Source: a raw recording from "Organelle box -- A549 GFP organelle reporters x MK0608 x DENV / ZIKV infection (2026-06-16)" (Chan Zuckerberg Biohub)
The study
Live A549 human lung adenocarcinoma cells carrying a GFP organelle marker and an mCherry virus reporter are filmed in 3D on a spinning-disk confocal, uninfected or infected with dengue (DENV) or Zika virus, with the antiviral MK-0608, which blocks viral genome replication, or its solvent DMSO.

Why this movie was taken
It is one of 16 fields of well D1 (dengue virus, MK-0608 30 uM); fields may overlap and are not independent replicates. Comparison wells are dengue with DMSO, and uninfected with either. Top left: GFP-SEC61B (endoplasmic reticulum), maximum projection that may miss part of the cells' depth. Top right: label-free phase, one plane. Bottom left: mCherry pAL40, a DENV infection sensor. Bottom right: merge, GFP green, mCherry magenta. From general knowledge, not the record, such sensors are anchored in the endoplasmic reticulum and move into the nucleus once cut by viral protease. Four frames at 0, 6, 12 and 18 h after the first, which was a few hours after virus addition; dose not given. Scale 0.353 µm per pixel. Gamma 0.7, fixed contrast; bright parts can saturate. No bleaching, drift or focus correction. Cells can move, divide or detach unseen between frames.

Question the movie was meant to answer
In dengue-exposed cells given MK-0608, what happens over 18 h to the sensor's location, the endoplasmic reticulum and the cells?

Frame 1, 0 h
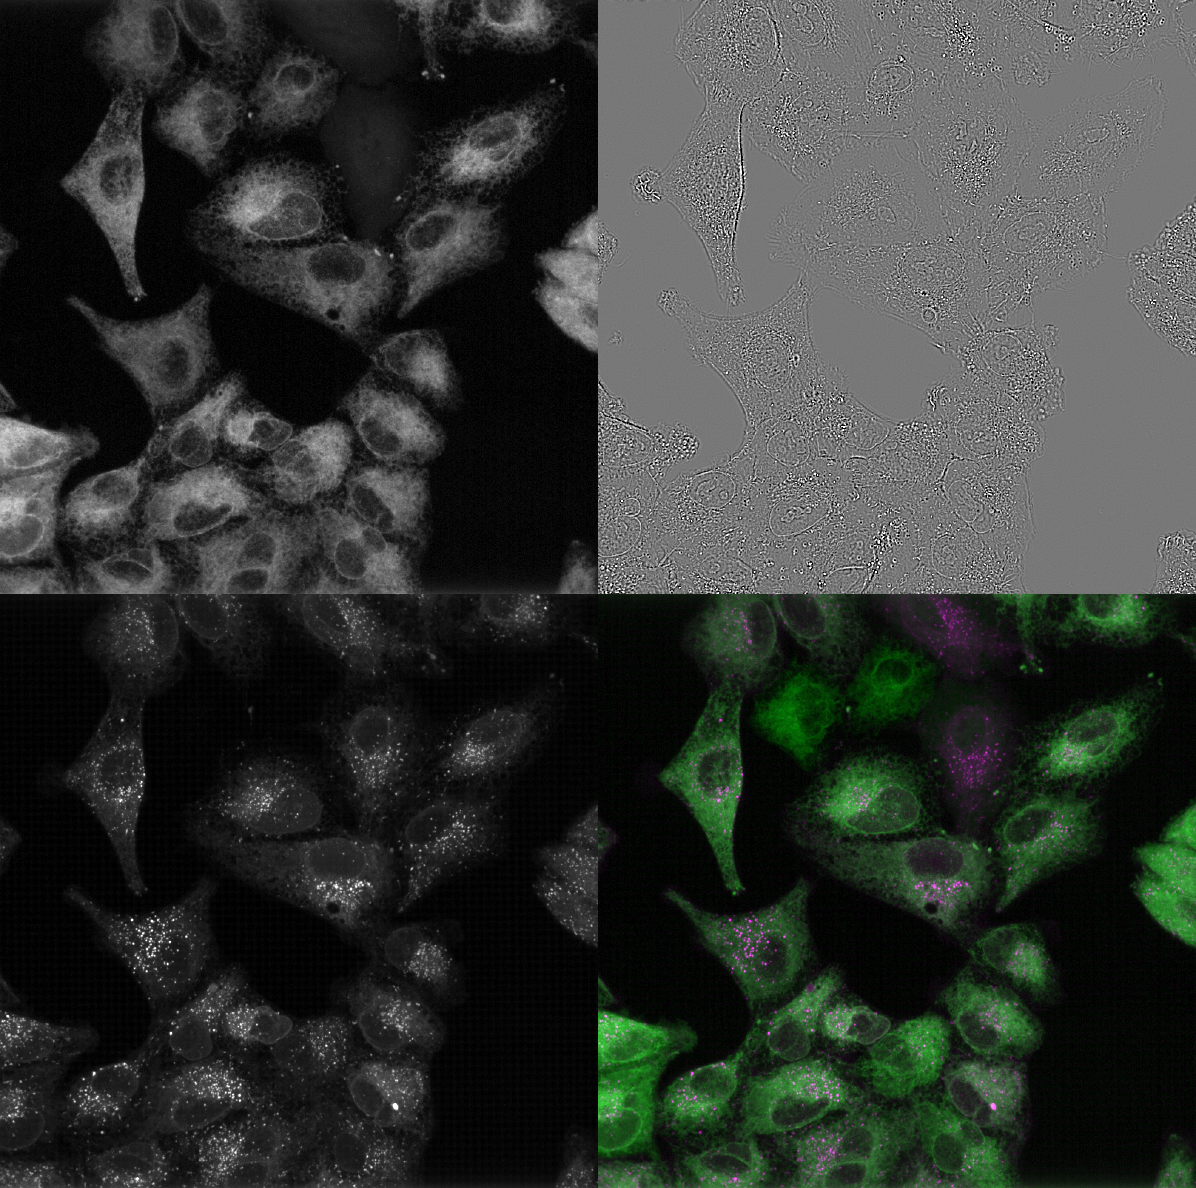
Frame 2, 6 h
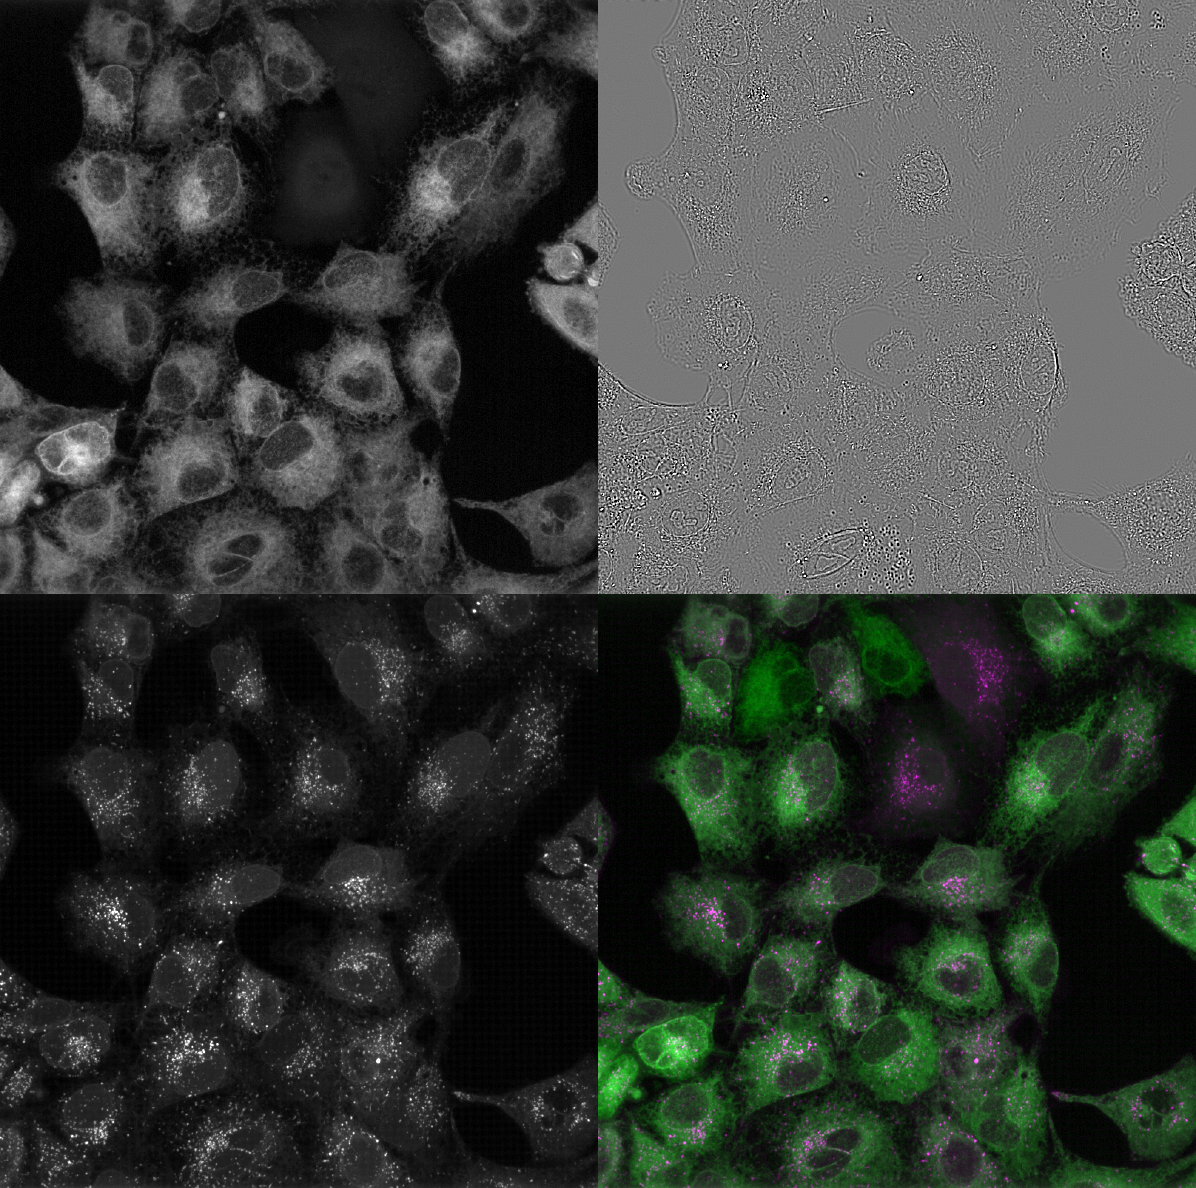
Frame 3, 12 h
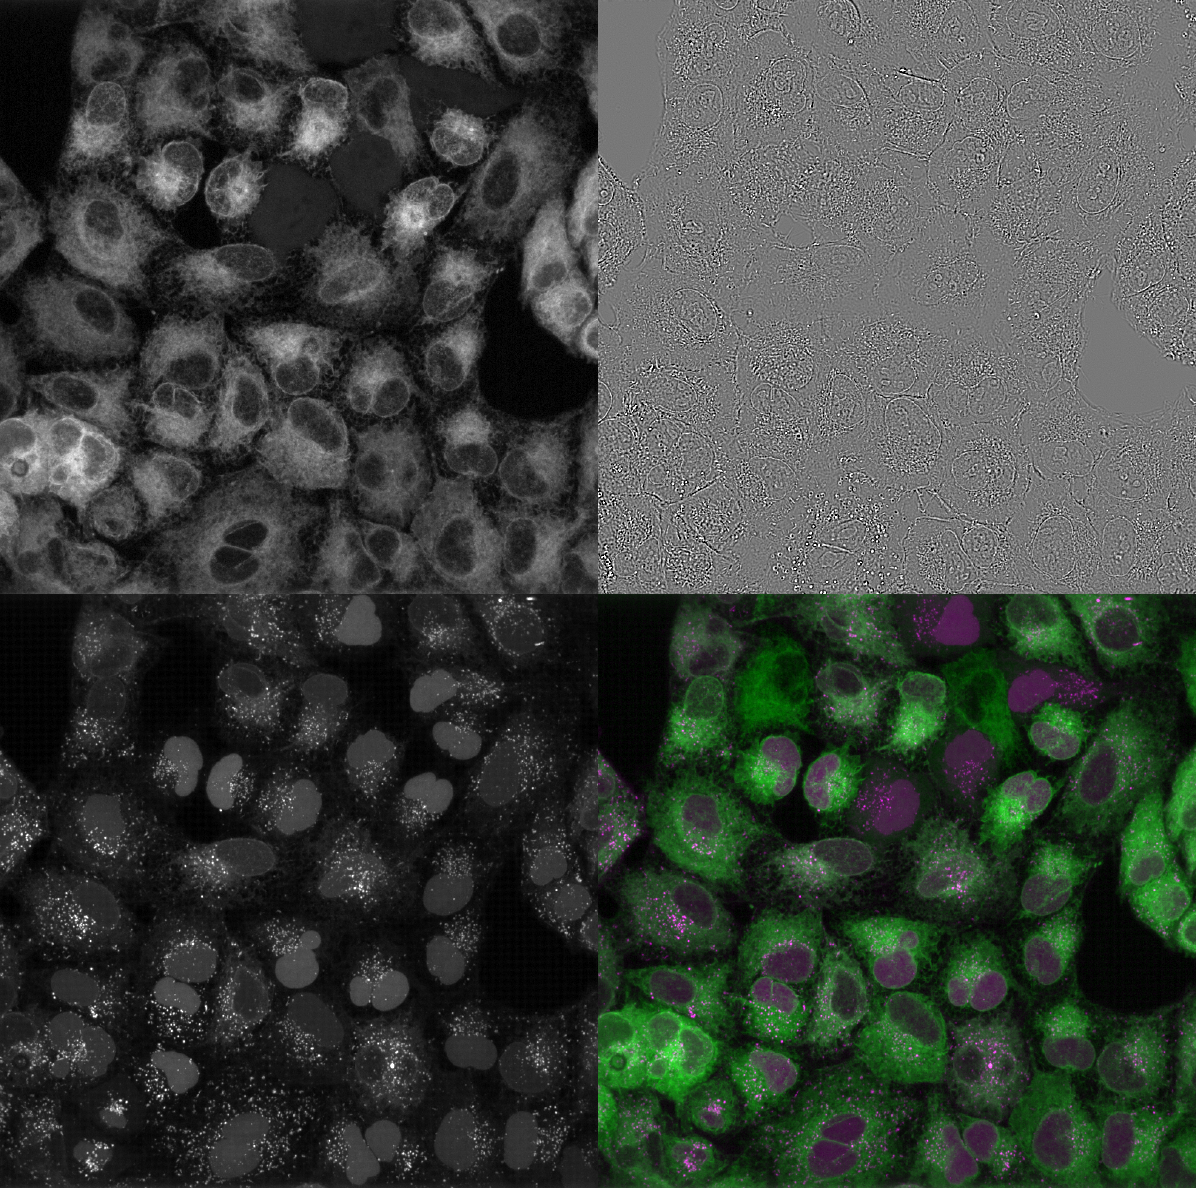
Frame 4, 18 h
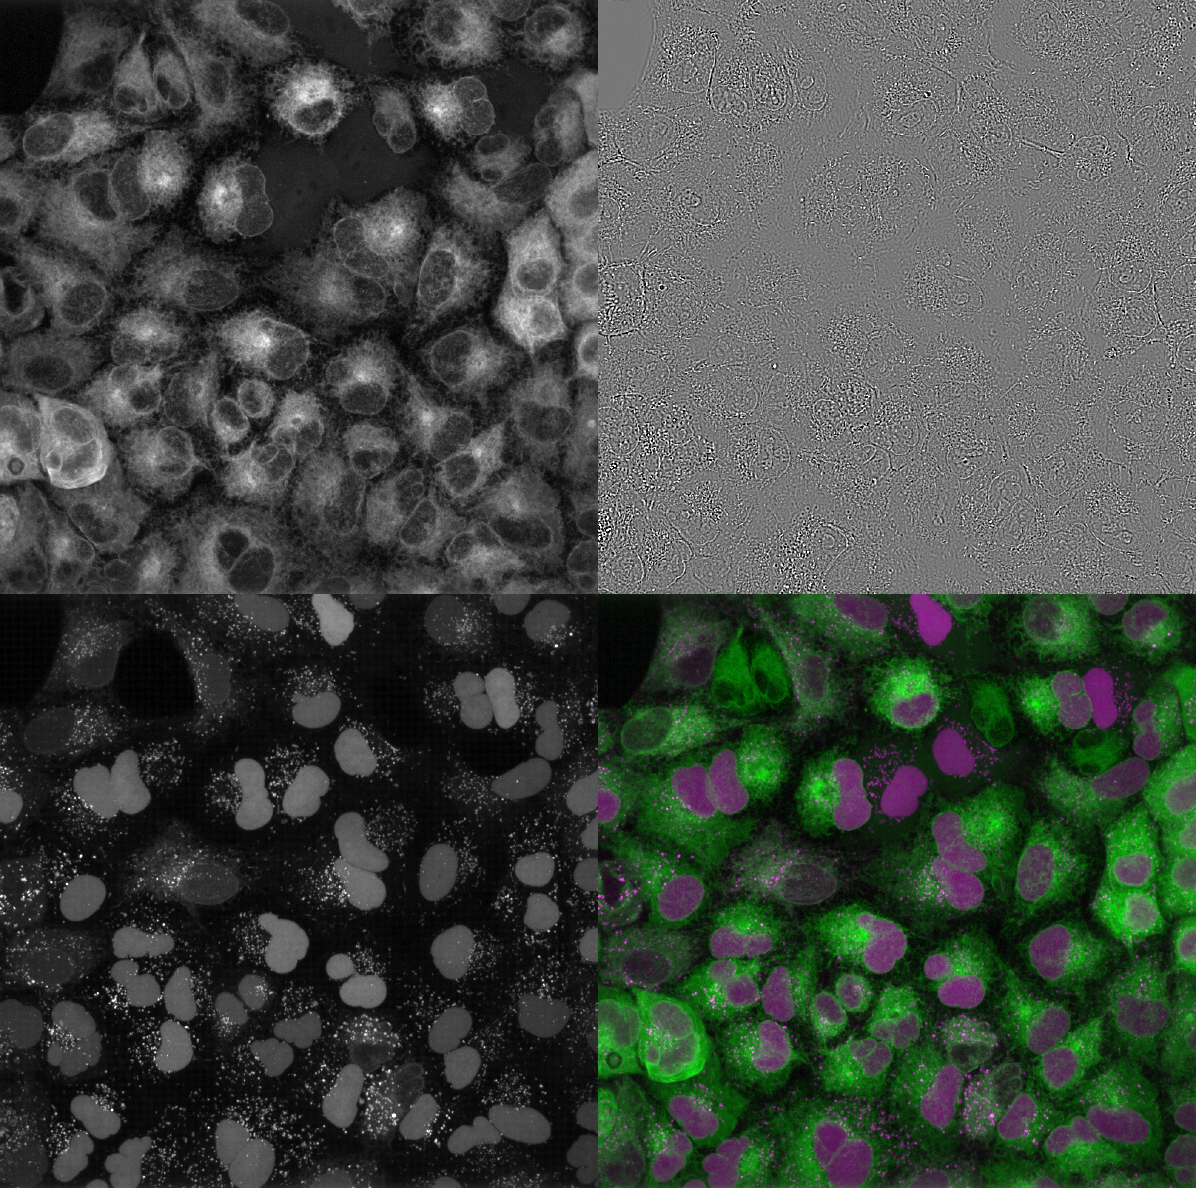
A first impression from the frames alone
SEC61B membrane gathers into one dense hub facing a nuclear concavity. Seen: at 0-6 h the ER is lacy with a mild juxtanuclear density. By 18 h many filled cells have a compact bright hub on one side of the nucleus, often in a notch, with thinner ER elsewhere. Known: flaviviruses concentrate ER in perinuclear replication compartments. Inference: hubs forming under a polymerase inhibitor suggest either that replication escaped or that viral proteins alone can gather ER. Contact with the notch does not show that the hub pushes on the nucleus. Cell rounding could also thicken ER in a maximum projection.

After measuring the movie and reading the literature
ER gathers beside nucleus despite antiviral, weakly
In two fields of dengue-exposed cells given a drug meant to stop the virus copying its genome, sharp bright patches of endoplasmic reticulum were more frequent at 18 h (32 of 124 measured peaks) than in three uninfected fields (11 of 161), but weaker than in the one infected field without the drug (41 of 59).

Three tests this claim needs could not be run: 3D thickness, staining for viral protein and RNA, and tracking of single cells. One that was run, outlining nuclei from the GFP channel, did not separate activated drug-treated cells from uninfected ones (2.43, n 27, vs 2.30, n 61; p 0.22). It misses many rounded hub cells, but it limits the claim.

What is seen: in dengue-exposed, MK-0608-treated cells a minority of endoplasmic reticulum (ER) peaks become sharp by 18 h. I compared each peak with the brighter ER around it, so that dark neighbours and the nucleus would not create a false hub. In the main field sharp peaks numbered 5/30, 2/41, 7/54 and 19/61 at 0, 6, 12 and 18 h; a second field of the same well had 13/63. Together that is 32/124, against 11/161 in three uninfected fields of similar cover, with or without drug. The second field is not separated by a wider measure. At 12 h the effect is a handful of cells, not a field-wide change.

The one field of dengue with solvent shows a stronger form: large smooth masses, 32/49 at 12 h and 41/59 at 18 h. The drug-treated hubs look like a weaker or later version. At 18 h sharpness rises with nearby sensor signal (rho 0.39 and 0.31), but not at 12 h.

The notch claim is not established. In sensor-filled nuclei the concavity often faces the ER peak (11/18 in main at 18 h), but with another outline so it does in uninfected fields (37/67) and not in main (8/25). Nuclei curved around their centrosomal region are ordinary (established knowledge); no push by the hub was tested.

A maximum projection could brighten the centre of small, thick cells. Uninfected fields argue against this as the whole cause, but rounded cells were not compared separately. Saturation and display scaling are unlikely.

The nearest paper opened, PMC10754076, already shows flavivirus ER concentrated beside the nucleus, and ER clustering by nonstructural proteins without the polymerase NS5. PMC9640912 links perinuclear ER to a nuclear dengue reporter; PMC13288479 finds asymmetric clustering in A549 with other flaviviruses. What remains new is only this case under MK-0608. Whether replication escaped or viral protein sufficed is unknown. Weaker hubs at similar sensor signal (about 1.5 vs 1.9-2.0) hint at decoupling, but accumulated sensor, differing baselines and single wells prevent a conclusion. No paper accompanies the record.

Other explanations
1. Cell thickness or rounding in the maximum projection: about 13 % as the whole cause. For: the 12 h hub cells are small and compact; a projection could make such a bright centre. Against: uninfected fields at similar cover have few sharp peaks (11/161). Rounded cells were not compared separately, and one mock peak reaches 1.98.
2. Ordinary juxtanuclear ER density beside the centrosome/Golgi and a normal nuclear bay: about 7 % for the hub excess, but the likely account of much of the notch alignment (mock 37/67). Against for hubs: 11/161 in mock, 19/61 in main.
3. MK-0608 alone: about 2 %. Uninfected MK-0608 fields 5/104 at 18 h, although B3 at 12 h was high by the biased GFP-outline measure.
4. ER stress/aggresome route to the MTOC: compatible with the main explanation and not separable; reported for ZIKV and WNV in A549.
5. Hub pushes on the nucleus: untested.
6. Saturation, display scaling: unlikely; fixed scale and about 0.001 % saturated pixels in main at 18 h.

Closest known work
Nearest: PMC10754076 (opened passages). ZIKV concentrates ER into perinuclear main replication compartments with sparser ER elsewhere; DENV also replicates in such compartments (supplement cited, not seen). NS1-4B without NS5 clusters ER too, and the paper cites that RC biogenesis is unaffected by loss of NS5 activity. Differs: HeLa, RR-mNeonGreen, no MK-0608 passage found. Left as new: only the case of SEC61B clustering in sensor-positive A549 cells under MK-0608.
PMC9640912 (opened passages): live DENV cells; perinuclear ER intensity rises and correlates strongly with nuclear infection reporter (n=14 infected). Differs: U2OS in the passages read; no polymerase inhibitor found.
PMC13288479 (opened passages): WNV/ZIKV in A549 and h-NPCs cluster modified ER asymmetrically at the MTOC, aggresome-like, above a viral protein threshold. Differs: no polymerase inhibitor or dengue result in the passages read.
PMC6714791 (opened passages): TBEV NS proteins without RNA replication make infection-like dilated ER and invaginations. Differs: EM scale.
PMC11915877 (opened passages): JEV NS1 concentrates ER.
PMC13517270 (abstract plus one uninformative read): ZIKV NS3 drives an RC-like structure.
PMC4862633 (listing only): 7-deaza-2'-C-methyladenosine inhibits ZIKV; no hub measurement in the abstract.

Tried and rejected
- Median-ring contrast: strongest in DENV+DMSO, main next (14/61 >3), D9 near mock (4/63 vs 4/160); inflated beside GFP-negative cells, so replaced by the upper-quartile ring.
- mCherry nuclear outlines: activated nuclei only, some GFP-negative, no mock control; gave a fall in main from 12 to 18 h.
- GFP-hole outlines: all conditions, but miss many rounded hub cells and catch gaps. They did not separate activated drug-treated cells from mock. I attribute this to selection bias, which is an inference; it counts against a general hub effect.
- Notch alignment as an infection effect: not established.
- 3D hub volume, single-cell tracking, staining: cannot be run on these data.

